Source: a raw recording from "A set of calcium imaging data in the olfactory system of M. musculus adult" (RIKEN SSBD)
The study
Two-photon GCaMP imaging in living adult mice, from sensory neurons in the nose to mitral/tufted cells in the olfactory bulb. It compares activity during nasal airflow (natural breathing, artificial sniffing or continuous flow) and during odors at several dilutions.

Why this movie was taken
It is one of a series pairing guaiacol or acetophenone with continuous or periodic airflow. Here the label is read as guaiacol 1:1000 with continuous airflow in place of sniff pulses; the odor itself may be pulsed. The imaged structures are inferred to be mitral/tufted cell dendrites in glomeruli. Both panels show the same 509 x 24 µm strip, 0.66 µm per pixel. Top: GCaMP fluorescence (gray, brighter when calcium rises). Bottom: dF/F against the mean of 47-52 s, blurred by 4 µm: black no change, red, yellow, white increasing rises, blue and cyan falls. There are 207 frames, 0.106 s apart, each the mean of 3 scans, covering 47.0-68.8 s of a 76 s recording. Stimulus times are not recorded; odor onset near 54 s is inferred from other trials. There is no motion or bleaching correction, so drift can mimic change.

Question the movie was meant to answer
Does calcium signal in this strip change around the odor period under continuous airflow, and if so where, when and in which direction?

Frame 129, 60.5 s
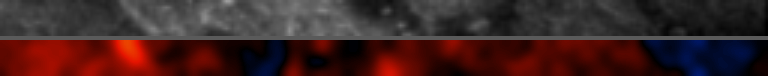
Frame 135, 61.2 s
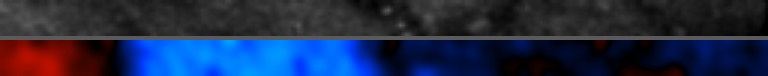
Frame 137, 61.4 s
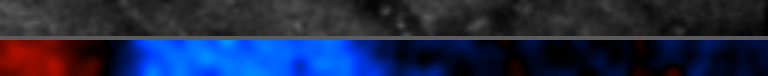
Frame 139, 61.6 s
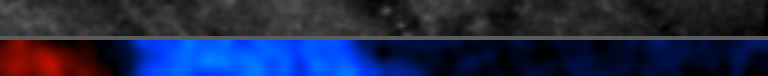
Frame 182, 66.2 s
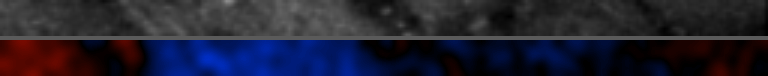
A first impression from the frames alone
A post-odor excited compartment with its own edge appears while the neighbouring patch is silent. Seen: this neuropil nearly returns to rest at 61.0 s, rises to about 18% at 61.2 s, stays raised for several seconds with small fluctuations (strong again near 64.4 s), and wanes near 68.2 s. A fairly sharp inner edge about 40 µm in divides it from neuropil that stays near rest, although during odor both parts rose as one zone. A small hot spot near that edge recurs at 61.3, 61.9, 62.6 and 64.4 s. Inference: this could be an off-response glomerulus, perhaps released from inhibition by the patch or driven by rebound; its start coincides with the patch's lowest point. Slow tissue drift could contribute to the late part.

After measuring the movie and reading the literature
After guaiacol, one small zone stays active
In four of four guaiacol trials, and none of two acetophenone trials, a small zone of a mouse's smell-processing tissue stayed active for at least 8 seconds after the odor while its larger neighbour fell below rest; in both trials with pulsed air that zone also nearly stopped following the air pulses.

What cannot be tested comes first. No blank trial, odor-duration series, wider field, sensory-terminal recording of this place or periodic acetophenone trial was available, so cause and mechanism are open.

The strip crosses several compartments of mitral/tufted dendrites (inferred label). The first reader saw that, after guaiacol, the outermost 40 um stays raised while the neighbouring patch goes dark. This is real. In the dF/F panel the zone is 7% at 61.0 s, 19% at 61.2 s and 9% by the end. Movement is at most 0.12 um in guaiacol trials.

The strongest evidence is repetition. Four of four guaiacol trials show the rise, the step at 40 um and the same small hot spot, with map correlations of 0.83-0.96. Zero of two acetophenone trials do, although the patch falls as deeply. Silence of the patch is therefore not sufficient to release the zone, which weakens the reader's favoured cause. Averaging, blur and excerpting are identical in all trials and cannot create a difference between odors.

Several measurements went against the first reading. Beyond 40 um the tissue is not at rest but grades to zero near 75-80 um. During odor the step is already there, reversed. The zone's minimum is not locked to the patch's. A rise in contrast before offset is seen in both continuous trials but is weak (152) or absent (151) in pulsed air.

The pulsed trials add something. Before odor the zone follows each clean-air pulse. After guaiacol its amplitude falls to about a fifth in 2 of 2 trials (0.146 to 0.030, 0.159 to 0.037), while the patch keeps 92-93%. In each trial 23 of 24 small blocks lose more than half, so this is not cancellation between pixels; a small remnant lies above the noise floor. The loss crosses the 40 um step and is partial at 46-70 um, so that step may not be a glomerular border.

I read the stretch as the margin of a glomerulus with a prolonged tonic response to guaiacol, most simply from lasting sensory drive, about 60% likely; rebound from inhibition remains possible. Both are inferences.

Odor-specific post-odor activity in mitral/tufted glomeruli is in print (PMC13066794), as are slowly returning and breathing-uncoupled excitatory inputs (PMC8059884). This is a new case of a known kind. What is left as new is the local loss of the airflow rhythm after odor, in two trials of one odor in one strip. The likely source paper could not be read.

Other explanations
1. OFF or rebound excitation on release from inhibition by the patch (about 25%).
For: the patch falls to about -0.5 just then; the zone dips and recovers in the main movie; textures differ between odor and post-odor; in the periodic trials a ramp before offset is weak (152) or absent (151).
Against: in 2/2 acetophenone trials the patch falls equally (-0.48, -0.49) without the rise, so patch silence alone is not enough. The zone was excited during odor. Its minimum is not time-locked to the patch minimum.

2. Residual guaiacol in the air line (about 10%; retention in mucus is not separable from the best explanation).
For: odor-specific, slow decay.
Against: leftover odor should arrive with air pulses, but the raised zone keeps only about a fifth of its rhythm. That expectation is an inference.

3. Drift or focus change (under 2%).
Against: shift at most 0.12 um in guaiacol trials; pattern repeats by odor; gradient correlation at most 0.28. Axial shift was not measured directly.

4. Out-of-focus light from the patch (under 2% for the rise, whose sign is opposite).
For: in guaiacol trials zone and patch pulses move together (coupling 0.14-0.17).
Against: coupling is only 0.009-0.013 with strong patch pulses in acetophenone, and the zone goes quiet while the patch still pulses. Leakage is capped near 5% (inference).

5. Slow hemodynamic or global brightening (under 3%).
Against: localised, odor-specific, small hot spot.

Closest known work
Nearest: PMC13066794 (passages opened), mouse M/T glomerular dendrites by two-photon during and after odors. Same: odor-specific post-odor activity in distinct glomeruli lasting many seconds; activity lost in glomeruli that were excited; release from inhibition suggested. Differs: passive odor presentation, whole-glomerulus analysis; in the passages read, no controlled airflow and no loss of airflow rhythm.

PMC8059884 (passages opened), glutamate onto M/T dendrites. Same: prolonged increases returning slowly after odor in some pairs; a glomerulus can be breathing-coupled for one odor and tonic for another; signals can facilitate during odor. Differs: tonic signals are described while odor is present; in the passages read, no test of the clean-air rhythm after odor.

PMC4219419 (passages opened): mitral cells occasionally show off-responses; none detected in almost 1000 tufted-cell-odor pairs. Differs: single cells.

PMC3610170 (passages opened): offset responses in awake mice can come from sniff bursts. Differs: here local and odor-specific, with airflow apparently imposed.

PMC3578271 (abstract only): juxtaglomerular cells code odor offset.

Left as new: the local loss of the clean-air rhythm after odor, in 2 of 2 trials.

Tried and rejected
- Drift: registration on bright spots, at most 0.12 um in guaiacol trials.
- Leakage from the patch: coupling and lag regressions. Guaiacol coupling of 0.14-0.17 alone could look like leakage; acetophenone coupling of 0.009-0.013 rejects it.
- Indicator saturation: intensity percentiles.
- Display scaling: dF/F panel decoded separately, same time course, about half the size.
- Repeated frames: minimum frame difference above 4 gray levels.
- Excerpting and averaging: the three-scan mean and 4 um blur act alike on every trial and compartment, so they cannot make an odor-specific local difference. Spatial cancellation of the rhythm was tested in 6-um blocks (23 of 24 fall by more than half in each trial). The excerpt ends at 68.8 s, so full recovery is unseen. The 47-52 s baseline makes every value relative.
- Frame-shuffled ramp p values: replaced by cycle-mean tests, which weakened the result.
- Onset locked to the patch minimum: not consistent.
- The 40 um edge as the limit of lost rhythm: rejected.
- Not testable: odor duration, blanks, wider field, periodic acetophenone.

